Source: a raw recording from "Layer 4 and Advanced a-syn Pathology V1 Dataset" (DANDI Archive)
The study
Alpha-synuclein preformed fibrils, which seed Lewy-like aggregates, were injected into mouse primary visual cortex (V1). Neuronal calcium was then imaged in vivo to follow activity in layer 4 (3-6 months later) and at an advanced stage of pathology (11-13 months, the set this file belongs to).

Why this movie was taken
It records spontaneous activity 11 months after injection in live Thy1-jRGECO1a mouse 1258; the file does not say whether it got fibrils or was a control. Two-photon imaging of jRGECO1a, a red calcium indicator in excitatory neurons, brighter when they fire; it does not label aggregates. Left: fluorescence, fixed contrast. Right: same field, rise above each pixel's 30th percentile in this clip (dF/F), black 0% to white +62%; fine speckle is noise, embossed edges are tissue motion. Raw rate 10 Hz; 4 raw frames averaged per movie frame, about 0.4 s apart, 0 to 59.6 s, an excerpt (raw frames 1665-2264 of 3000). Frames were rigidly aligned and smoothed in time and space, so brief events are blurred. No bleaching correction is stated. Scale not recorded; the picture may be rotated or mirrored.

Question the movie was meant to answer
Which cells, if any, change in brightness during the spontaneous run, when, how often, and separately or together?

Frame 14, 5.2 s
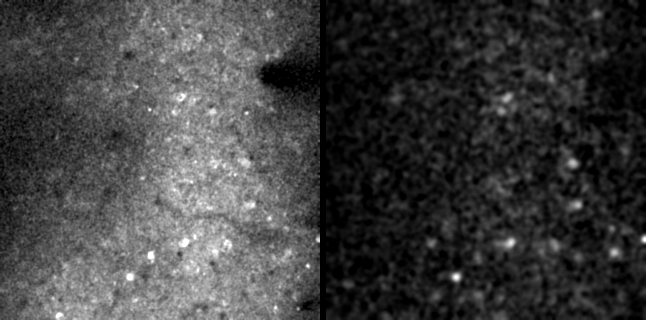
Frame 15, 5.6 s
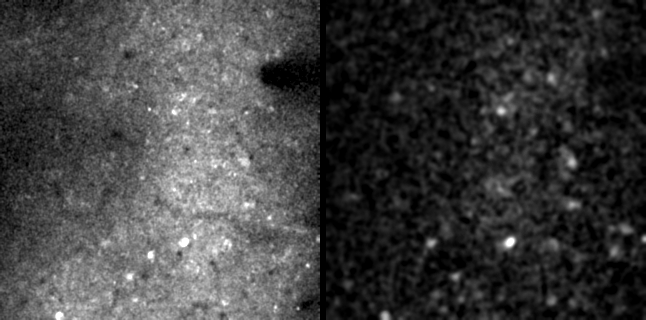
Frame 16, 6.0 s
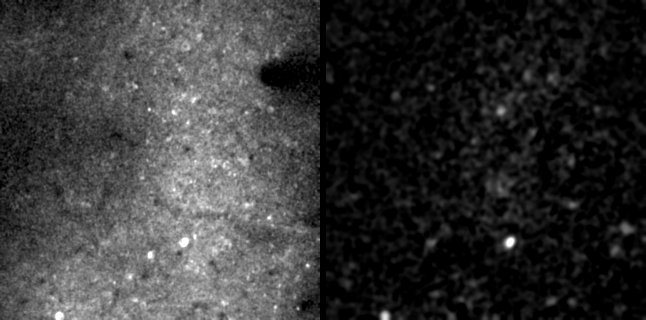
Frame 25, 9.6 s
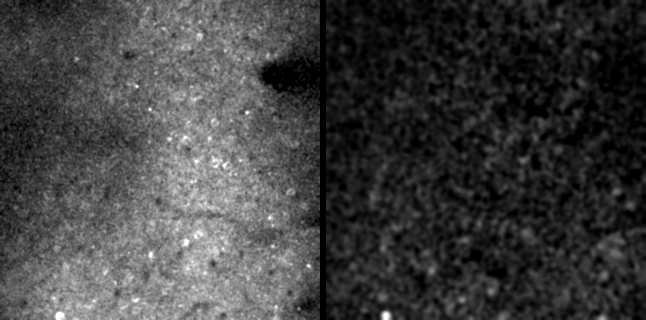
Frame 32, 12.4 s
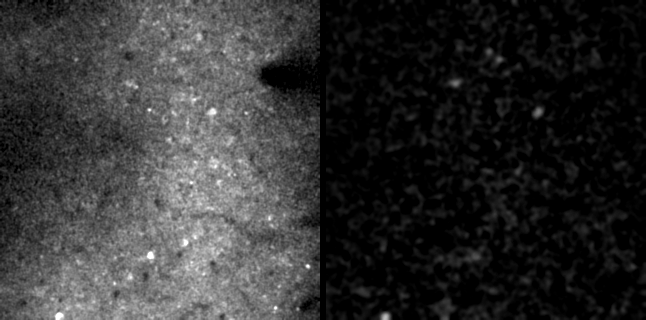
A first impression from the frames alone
The same somata seem to join two broad episodes, 49 s apart, in a similar order. Seen: at 4.8 s the strongest soma lies where the 54 s leader does. By 5.2-5.6 s it wanes, the soma above it and an adjacent elongated patch are raised, and the lower soma reaches the top of the scale. At 53.6-54.0 s the leader is again strong early; the upper soma and a similar patch follow, the lower soma strengthens by 55.2 s, and the upper soma outlasts the leader at 56.0-56.4 s. The notes did not link these episodes. Inference: a recurring local sequence, from shared wiring or fixed differences in threshold. Caveats: only two instances; the leader fires without the others at 13.6 s; the upper soma is already faint at 52.4 s and the lower soma weak at 4.8 s; clipping hides peaks.

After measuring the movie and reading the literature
Same cells joined two episodes; order not shown
In one minute of spontaneous activity in one mouse's visual cortex, three named neurons brightened in both of two population episodes, but their full firing order did not repeat, and the one pair that kept its order (3 of 3 events) was no more than a search through all pairs would give by chance.

The deciding tests first. A repeated sequence needs more onset agreement than shuffling gives, and a special pair must stand out among all pairs. Neither holds. Of 106 active cells, 13 joined both episodes, and their onset orders are nearly unrelated (tau 0.18, p 0.44); matching triples (25 of 84 at the middle threshold, 14 expected) are not significantly more common than shuffled ones (p about 0.14). A simulated control shows that this test would nearly always catch a precise two-second sequence in 13 cells, but often miss a jittered or shorter one. So a strict sequence is unlikely and a loose one remains undecided. The decisive 10 Hz, 3000-frame data were not available.

What is seen: three of three named somata brighten in both episodes, at the same positions, with tissue movement under half a pixel. The elongated patch is not demonstrably the same object; it is a distinct spot at 54 s and a faint smear a few pixels away at 5.2-5.6 s. The leader precedes the upper soma in two of two episodes, by 1.0 and then 0.45 s. The upper precedes the lower in only one of two at fixed thresholds, and the close pair rises with the leader. The lower soma has 12-15 onsets in the minute, so its presence in both episodes says little.

One correction favours the first reader: the leader's 13.6 s event, offered as a counterexample, is followed by the upper soma at 14.0-14.8 s, making three of three leader events. But the pair's correlation ranks only 101st of 5550 pairs, falls to 0.22 (p 0.27) outside the two episodes, and one such always-following pair is what chance provides. The upper soma also fires without the leader three times.

Frame averaging and smoothing cannot create these events, but they blur onsets by about a frame, and clipping hides peaks in the second episode. The excerpt supplies only three leader events.

The best account, by inference, is ordinary loosely synchronous activity; wiring, thresholds and shared input are untested. Sharing across episodes was slightly above expectation (13 against 9.2, p 0.04), in line with recurring ensembles already reported in mouse visual cortex (PMC8376248). Nothing new is established. Four other movies showed no average conserved order, and none contains these cells. Treatment is not recorded, so nothing here bears on disease.

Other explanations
1) A true but jittery local sequence, from wiring or fixed thresholds: about 7%. Untested cause. Against: tau 0.18; lags differ two-fold; the cell at 288,252 follows the leader by 0.75 s, then about 2 s. For: leader and close pair early in 2 of 2; overlap p 0.04. Not excluded: for 13 cells, power is 0.99 for a precise 2 s sequence and 0.74 with 0.3 s jitter, but 0.26 with 0.6 s jitter and 0.19 for a 1 s sequence with 0.3 s jitter (the simulation omits real background and clipping). 
2) A specific correlated leader-upper pair, from shared input: about 10%. For and against as above. 
3) Motion, focus or neuropil artefact making the somatic events: about 3%. Against: shifts at most 0.5 px, compact footprints, local subtraction, peaks at different frames. Neuropil does inflate the patch. 
4) Patch as a different or overlapping neurite: likely, for the patch alone; its shape and position differ at 5.2, 25.6 and 54 s.

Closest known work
Nearest: PMC8376248 (opened by passages): mouse visual cortex layer 2/3, spontaneous two-photon imaging; ensembles stable for weeks, and seqNMF sequences in about 1 s windows persisting across days (Fig. 4 supplement 3 caption). Same: spontaneous recurrence of co-active V1 cells. Differs: formal detection over many events, GCaMP, no fibrils. What is left as new here: nothing established. 
PMC8643497 (opened by passages): striatal fibril seeding, somatosensory cortex; pairwise correlation raised during whisking, not at rest; no sequences in the passages read. 
PMC6181368 (opened by passages): Thy1-jRGECO1a half-decay 110-180 ms, faster than this movie's frames. 
PMC3689151 (not opened; search result): repeated spike sequences, hippocampal CA3 ex vivo. 
PMC4815764 (not opened; search result): repeating patterns in synchronised bursts on an electrode array.

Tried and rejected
Tests that cannot be run: 10 Hz unclipped traces over all 3000 raw frames, and treatment or behaviour. Left-panel traces for the lower soma: clipped at rest, so dF/F used. Independent-shift null for shared participation (2.8-3.4 expected, p 0): too easy, since it destroys population episodes. The leader-upper pair as exceptional because it ranks 1st of the leader's 105 partners: rejected once compared with all 5550 pairs and outside the episodes. Registration of the mouse's other runs: failed. Episode 1 as exceptional: 22 active cells is the 86th percentile of 3.2 s windows; episode 2 (43) the 97th. Processing: averaging four raw frames, 1-2-1 smoothing and clipping cannot create the events but blur onsets to about a frame and distort half-peak times in episode 2; spatial smoothing may merge patch and soma; the 60 s excerpt leaves only 3 leader events.

